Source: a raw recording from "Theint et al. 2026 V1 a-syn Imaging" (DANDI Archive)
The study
The authors inject primary visual cortex (V1) of Thy1-jRGECO1a mice with alpha-synuclein pre-formed fibrils, which seed aggregates, or a control solution, and image the awake mice through a cranial window over the following months, to ask how cortical alpha-synuclein pathology affects spontaneous and visually evoked activity.

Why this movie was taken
It is one of many recordings in the collection, not chosen for what it shows. Awake, head-fixed, upper layers of V1, 5 months after injection; fibrils or control is not stated. jRGECO1a brightens when neurons and their processes fire; aggregates are not reported. Left: fluorescence, fixed contrast. Right: same field, dF/F above each pixel's 30th percentile, 0% black to +64% white; faint flickering grain is photon noise. Clip 0 to 59.6 s, 150 frames, each averaging 4 raw frames (10 Hz), so about 0.4 s apart; pixels stated as 1.1 µm. By protocol, gratings in one of 8 directions were shown to the opposite eye for 1 s, then 3 s gray; onsets and directions are not in the file. Frames rigidly aligned; motion in depth and bleaching uncorrected.

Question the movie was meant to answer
Which cells or processes change in brightness during grating presentation, when, and how often?

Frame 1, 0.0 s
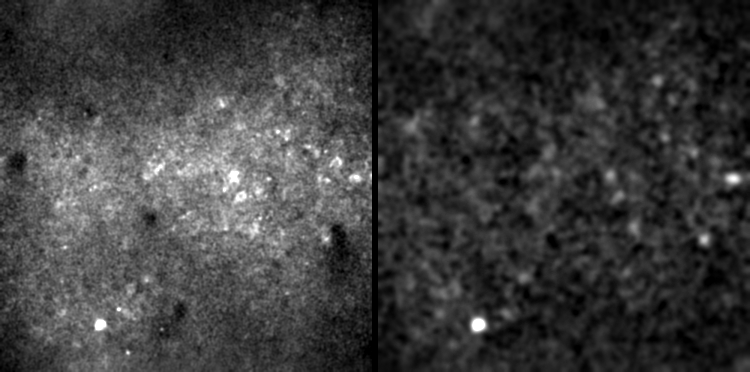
The tissue is the upper cortex of an awake mouse's V1, where excitatory neurons carrying jRGECO1a sit in a felt of dendrites and axons. When a neuron spikes, calcium enters through voltage-gated channels, binds the sensor and quickly brightens it; pumps and buffers then clear it. In anaesthetised Thy1-jRGECO1a mice the signal halves within about 0.1–0.2 s of the last response peak (PMC6181368), so a glow lasting several frames here would imply continued spiking. Many V1 neurons prefer particular grating directions, so any one cell should answer only some trials, while running and arousal can also drive activity. The experiment asks whether seeded alpha-synuclein changes these patterns, but this animal's treatment is unknown and aggregates are not visible here.

At this moment few cells are strongly active. One compact, roughly soma-sized structure in the lower left is far above its own baseline, saturating the dF/F scale, so it is probably a cell body already mid-transient. A smaller structure at the right edge and another below it are also raised. The bright cluster of somata or processes mid-field is only modestly raised in dF/F, so its brightness mostly reflects resting fluorescence, from expression or resting calcium. The diffuse neuropil stands about 10% above its low baseline, so many fine processes are mildly active. Dark gaps are probably blood vessels, which contain no sensor. Whether a grating is on cannot be told.

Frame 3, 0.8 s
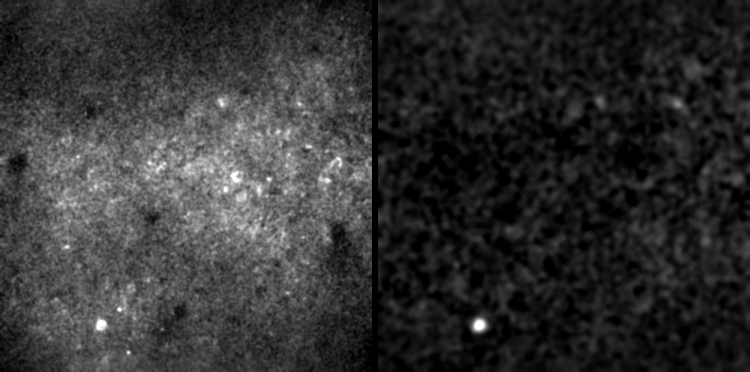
Activity in the upper cortex is subsiding, as calcium is probably being cleared faster than new spikes bring it in. The neuropil, which pools signal from many fine dendrites and axons, dims broadly over 0.8 s, from about 11% to 5% dF/F. The right-edge structure falls to less than half within 0.4 s and keeps falling, and its neighbour below does much the same. An upper-middle structure brightens briefly at 0.4 s and is well down by 0.8 s, so the active structures do not peak together.

The lower-left presumed soma stays at the top of the scale throughout. Since the sensor itself would lose most of its signal within 0.8 s, continued firing is the likely reason, though the transient's start was missed. The quick falls in the other cells are what the sensor gives when spiking simply stops. This decline could follow a grating or a change in arousal; without onset times, neither can be assigned.

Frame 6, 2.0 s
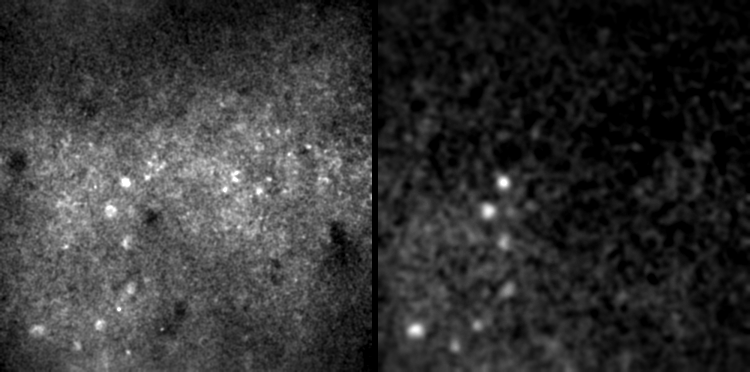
A group of neurons in the left half of the field is now being recruited together, while the earlier active cell partly recovers. Between 0.8 and 1.2 s the neuropil brightens modestly across much of the field. At 1.6 s two compact, soma-sized structures left of centre and one near the lower-left edge light up, and all three are stronger by 2.0 s, near 60% dF/F. Weaker ones between and below them follow, so spiking is probably still adding calcium faster than it is cleared.

Neuropil around these cells stays raised while the upper right falls, which suggests a shared local input. A grating is a good candidate, but arousal or spontaneous activity could do the same. A depth shift alone is less likely, because a small bright spot among them stays steady.

The lower-left presumed soma drops from saturation at 0.8 s to roughly 30–35% by 1.6 s and holds there at 2.0 s, partly on the raised neuropil. Its firing has probably slowed, though it has not returned to baseline.

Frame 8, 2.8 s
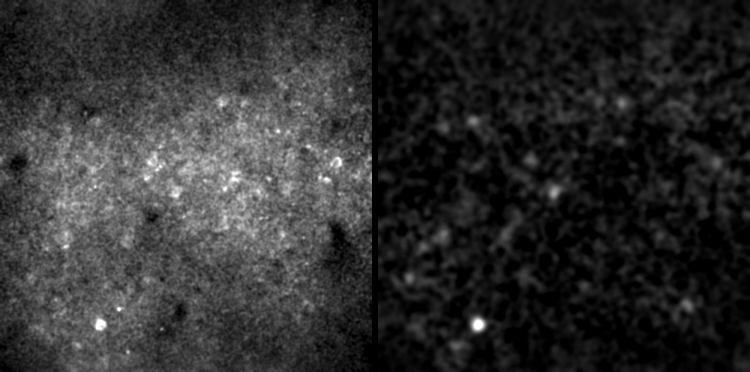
Activity in the left-hand group ends abruptly, while one neuron below it takes over as the strongest signal. Between 2.0 and 2.4 s the three brightest cells fall to about a third of their level, and by 2.8 s they are near or at baseline; the surrounding neuropil dims with them. A shared input has probably ended. Such a drop needs no other cause, since jRGECO1a in these mice can lose more than half its signal in 0.4 s once spiking stops (PMC6181368). The fixed texture of the tissue between active cells does not change, so a large depth shift is unlikely.

The lower-left neuron, about half-way up the dF/F scale at 2.0 s, saturates it at 2.4 s and stays there at 2.8 s while a small spot beside it holds steady. That favours a real burst sustained by continued spiking. A small mid-field structure rises modestly, whereas an angular one at upper left appears at 2.4 s and is already lower. This staggered activity could follow a grating or be spontaneous.

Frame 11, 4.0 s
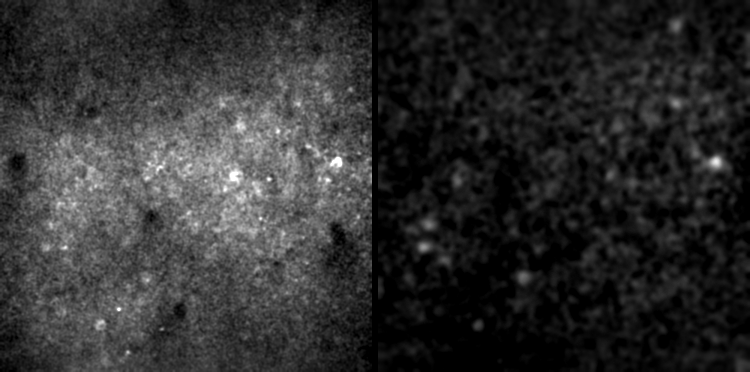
Activity passes from the lower-left neuron to one near the right edge. The lower-left cell has probably tapered off its burst: its dF/F falls stepwise from saturation at 2.8 s to 14% by 4.0 s, while the small spot beside it stays steady. That decline is slower than the sensor's own decay, so some spikes probably continued as the burst waned.

The right-edge cell shows a ring at 2.8 s, as expected of a soma whose sensor is excluded from the nucleus. It is near baseline at 3.2 s, very bright at 3.6 s and still high at 4.0 s, so a burst probably began between 3.2 and 3.6 s. It lies roughly 25 µm from the structure that was brightest at the right edge at 0.0 s, so it is a different cell and its firing is not a repeat of that one.

Neuropil falls at 3.2 s, then rises modestly at upper right by 4.0 s, after that cell's onset, hinting at wider input. The angular upper-left structure holds its lowered level to 3.2 s before fading.

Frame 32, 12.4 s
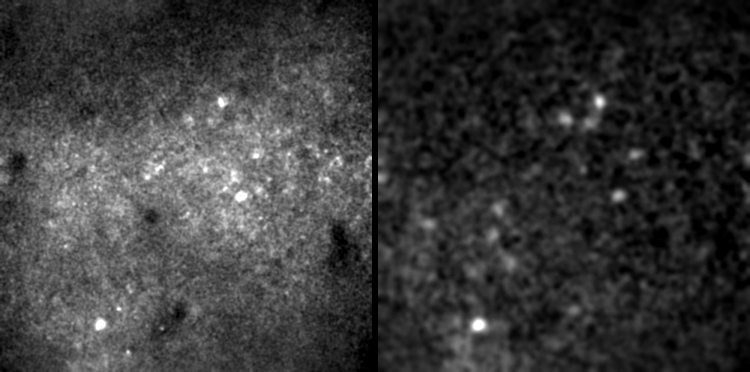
The upper cortex shows two more broad activations in turn before it recruits many neurons at once. At 5.2–6.0 s neuropil rises across almost the whole field, to about 18% on the left, while few somata fire; the left-of-centre cell that was bright at 2.0 s answers only weakly. An upper-middle soma then bursts at 6.4–7.2 s, after the neuropil has fallen, and single cells at the right edge and far left fire at 8.8 s. The left-of-centre cell is strong again from 9.6 to 10.4 s over a modest neuropil rise, then both drop by 10.8 s. Its peaks at 2.0, 5.6 and 10.0 s are about 4 s apart, which makes grating drive a real candidate.

The upper-middle soma brightens again by 12.0 s. By 12.4 s two neighbours, two mid-field cells and several weaker ones on the left have joined, with neuropil rising in the lower left. The strongest is the lower-left neuron that burst at 2.4 s, saturated again after little sign at 12.0 s, while the small spot beside it barely changes. Its two strong onsets are 10 s apart, not a multiple of the trial, so this neuron does not simply follow every grating.

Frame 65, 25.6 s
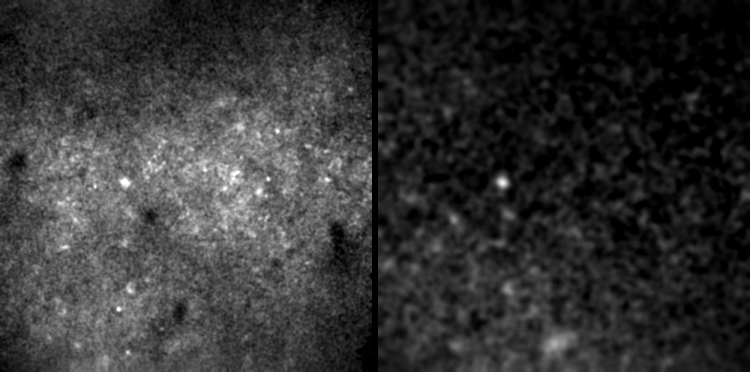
The cortical network alternates between a left-hand set that recurs about every 4 s and other cells that fire between. The left-of-centre soma brightens from 12.8 s, peaks at 14.0 s with a column of cells below it, and returns at 17.2–18.4, 21.2–22.0 and 25.6 s. Lower-left neuropil rises at nearly the same times. That regularity matches the trial period, so grating drive is now the leading explanation for this soma.

The lower-left neuron stays bright to 13.2 s, bursts briefly at 15.6 s, builds to saturation at 19.2 s and fires again at 23.6 s, fading by 24.4 s. Its gaps of roughly 3 to 5 s are less regular, and these three later bursts fall between the neuropil rises, so it may be released when the others are driven, or follow arousal.

At 14.4–15.2 s dF/F falls almost to nothing across the field; a loss this uniform may be partly optical. Upper-right neuropil, with small spots and fine, possibly dendritic lines, rises at 23.2–23.6 s and again at 24.8 s, then falls as lower neuropil brightens at 25.2 s. Local input has probably shifted. The steady spot beside the lower-left neuron persists.

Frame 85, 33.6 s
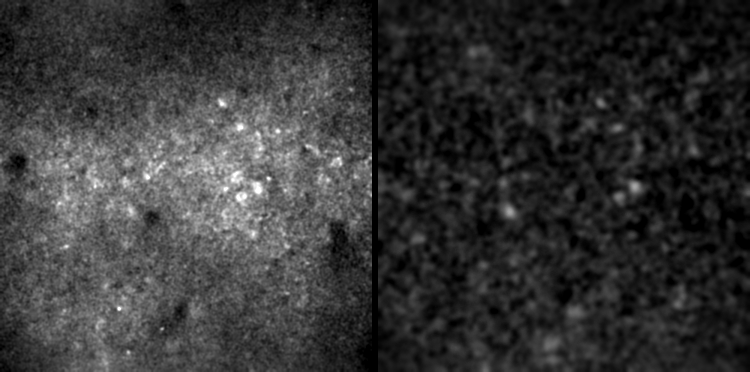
The cortex runs through another staggered bout and is now at low, scattered activity. The left-of-centre soma falls by 26.4 s, flickers at 27.2 s, off its 4 s rhythm, and upper-right and right-edge cells fire near 28.4–28.8 s. At 29.6 s the left-of-centre soma, a cell just below it and an upper-middle cell are all strongly raised. Only the first stays at its peak at 30.0 s.

The lower-left neuron then bursts between 30.0 and 30.4 s, saturates through 31.6 s and is gone by 32.4 s. Holding saturation for over a second points to sustained spiking, and its fast loss afterwards to firing that stopped. It comes nearly 7 s after its last burst, which still argues against a fixed delay after every grating. By contrast, the left-of-centre soma is active near 21.6, 25.6 and 29.6 s and is starting to rise at 33.6 s, when the cell below it is also modestly raised. That suits the 4 s trial.

Neuropil collapses field-wide by 31.2 s and recovers by 33.2 s, while the lower-left neuron first stays bright. Shared input may have lapsed, though a uniform optical change could contribute. The modestly raised mid-field pair is probably two somata, one ring-shaped.

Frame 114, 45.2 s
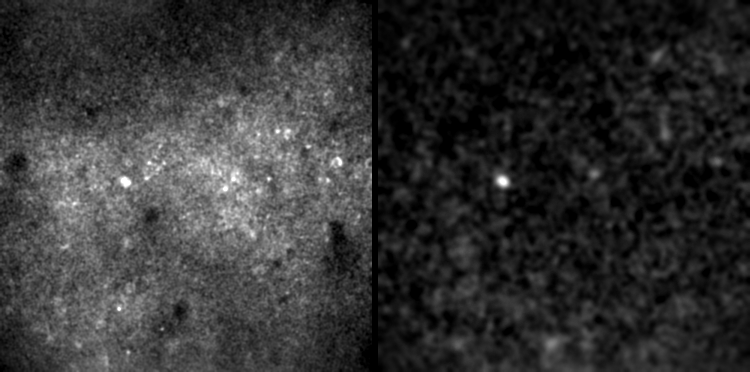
The cortex passes through another alternation of its two activity patterns, and one soma is now firing again. The left-of-centre soma peaks at 34.0 s and again at 35.2 s, is almost silent when neuropil rises at 37.2–37.6 s, and the whole field dims by 38.4–39.2 s. The lower-left neuron bursts modestly near 36.4 s and from 40.0 to 41.6 s, beside a strong right-edge cell.

Neuropil then climbs from 40.8 to 42.0 s as the left-of-centre soma brightens to saturation. By 42.4 s three other somata below it are active, while the lower-left neuron has gone dark. All four outlast the neuropil, which is low by 42.8 s. Because the sensor decays quickly, their persistence suggests that spiking continued after shared input ended.

The left-of-centre soma fades by 44.0 s, and an upper-middle soma peaks late, at 43.2–43.6 s. At 44.0 s two of the lower cells drop while the lowest of the column, which lies close to the steady spot, rebrightens, probably through a second burst of its own.

After near quiet at 44.8 s, the left-of-centre soma is strong again at 45.2 s. Its activity near 34.0, 41.6 and 45.2 s keeps the 4 s rhythm, strengthening the case for grating drive, while the weak answer near 37.2 s shows that not every trial succeeds.

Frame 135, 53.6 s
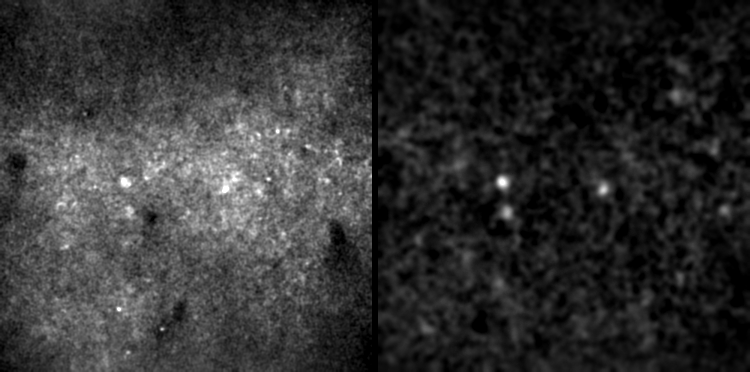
The cortex again alternates between different sets of neurons, separated by phases of low activity. The left-of-centre soma stays saturated to 46.0 s and falls by 46.8 s. The lower-left neuron and an upper-middle soma then fire at 47.2 s, and a right-edge cell holds a moderate signal to a peak at 48.8 s. The left-of-centre soma returns at 49.2 s and fades by 50.0 s. At 50.4 s dF/F falls almost to nothing across the field; lapsed input may contribute, but a fall this uniform is probably partly optical.

By 51.2 s a tight mid-field cluster fires, one cell saturating, and is almost gone by 52.0 s, while a cell below the steady lower-left spot outlasts it. That local, brief burst suggests input shared by neighbours, and its loss is no faster than the sensor allows once spiking stops.

The left-of-centre soma switches on again by 53.2 s, and by 53.6 s the cell just below it and a mid-field cell outside the cluster join. Two of these three were also raised at 49.6 s. Onsets at 45.2, 49.2 and 53.2 s are evenly 4 s apart, which strongly favours grating drive. A soma that answers successive trials, when the gratings can take eight directions, is probably broadly tuned or responds to the appearance of the grating itself.

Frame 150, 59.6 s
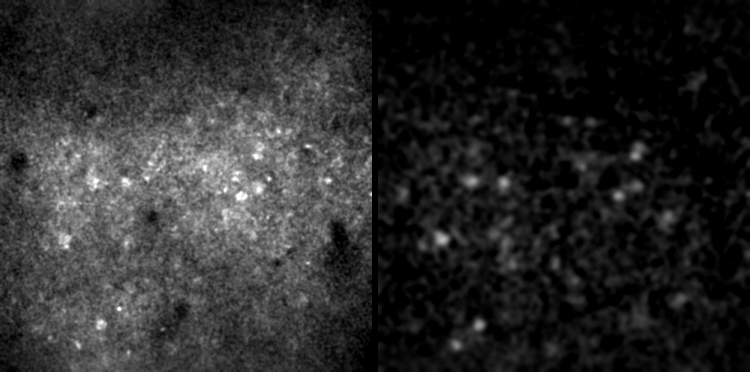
The cortex dims almost to silence at 54.4 s, fires another staggered bout, and then changes its active set. The lower-left neuron fires modestly at 56.0–56.4 s, before the next broad rise. The left-of-centre soma saturates from 56.4 s, joined at 56.8 s by a mid-field cell that was also in the 51.2 s cluster. The mid-field cell halves within 0.4 s, while the soma stays saturated through 58.4 s, probably from continued spiking. Neuropil below brightens at 57.2–58.0 s as several lower cells strengthen, which suggests local input recruiting them, and some stay bright after it fades.

By 59.2 s the soma and the lowest cell of its column are faint. Two mid-field neurons to the right, one at far left and the lower-left neuron itself are now the strongest. This is a different set from the 51.2 s cluster, and the fixed tissue texture does not change with it, so a real change of active cells is more likely than a large shift in focal depth. The lower-left neuron again fires as the left-of-centre soma wanes.

The soma's onset at 56.4 s is slightly early for the 4 s rhythm, and its weak rise at 59.6 s falls between beats, so not all of its activity can be tied to gratings.

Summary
Excitatory V1 neurons admit calcium when they spike, and jRGECO1a reports this as somatic transients over a pooled neuropil signal. Two patterns alternate. Left-hand and lower neuropil rises about every 4 s, at roughly 1.6, 5.6, 9.6, 13, 17.2, 21.2, 25.4, 29.6, 33.6, 37.4, 41.8, 45.4, 49.2, 53.4 and 57.6 s, and 4 s is its strongest period. The left-of-centre soma joins clearly in 13 of these 15 cycles, weakly at 5.6 s and barely at 37.2 s, with extra firing near 27.2, 35.2 and 59.6 s.

Other cells fire mostly between the rises. The lower-left neuron was active from the start and again near 2.4, 12.4, 15.6, 19.2, 23.6, 30.4, 36.4, 40.8, 47.2, 56 and 59.2 s. The whole field dims by about 13%, nearly uniformly, at 14.8, 26.4, 38.8, 46.4, 50.4 and 54.4 s, which may be partly optical or vascular. The fixed texture between active cells stays the same, so large depth shifts are unlikely; small ones cannot be excluded. I saw no lasting network change.

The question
Largely, for timing. The left-of-centre soma (2.0, 25.6, 45.2 s), several cells below it and the neuropil brighten for about 1–2 s once per 4 s, matching the trial. Another grating recording from this mouse and one from a different mouse also show 4 s periodicity, whereas one from a third mouse facing a black screen does not, so I rate grating drive as very likely. Vessels brighten only about half as much as nearby tissue and the rise is graded across the field, so uniform screen light cannot explain all of it; grating-locked movement remains possible. The lower-left neuron (0.0, 2.8, 12.4 s) fires at least eleven times at irregular intervals, so it is not simply grating-driven. Onsets are not in the file, so no change can be assigned to grating or gray, and direction tuning cannot be read, though a soma answering 13 of 15 cycles is probably broadly tuned or responds to grating appearance. Treatment effects cannot be judged.

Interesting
1. Some neurons do the opposite of the neuropil. Upper-middle (6.8, 43.2 s), mid-field, upper-right and right-edge (3.6, 40.4 s) cells are almost never active during the 4 s rises but fire in 10–21% of the other frames. The lower-left neuron leans the same way, less firmly, with exceptions at 12.8 and 41.2 s. Gratings might suppress these cells, or they might prefer the gray screen or grating offset. The timing is clear, the cause unknown. Recorded onsets, a volume scan and a calcium-insensitive structural marker would separate these.

2. Neuropil rises widely while only a few somata fire (5.6 s), and at 42.4–42.8 s four somata outlast it. In mouse V1 layer 2/3, neuropil answers gratings more reliably than nearby cells (PMC5519560), so it may report shared input that few cells convert into spikes. Confidence is moderate, because some screen light could add to neuropil. Blank-screen trials and axon-targeted sensors would test it.

3. A small spot near the lower-left neuron stays bright while that soma almost disappears (45.2 s). jRGECO1a accumulates in lysosomes in these mouse lines (PMC6181368), as fluorescent, unresponsive sensor (PMC4846379), so this is a likely identity; autofluorescent lipofuscin is another. Its steadiness is partly hidden by display saturation. Spectral imaging and post-mortem staining for LAMP-1 and phosphorylated alpha-synuclein would help.

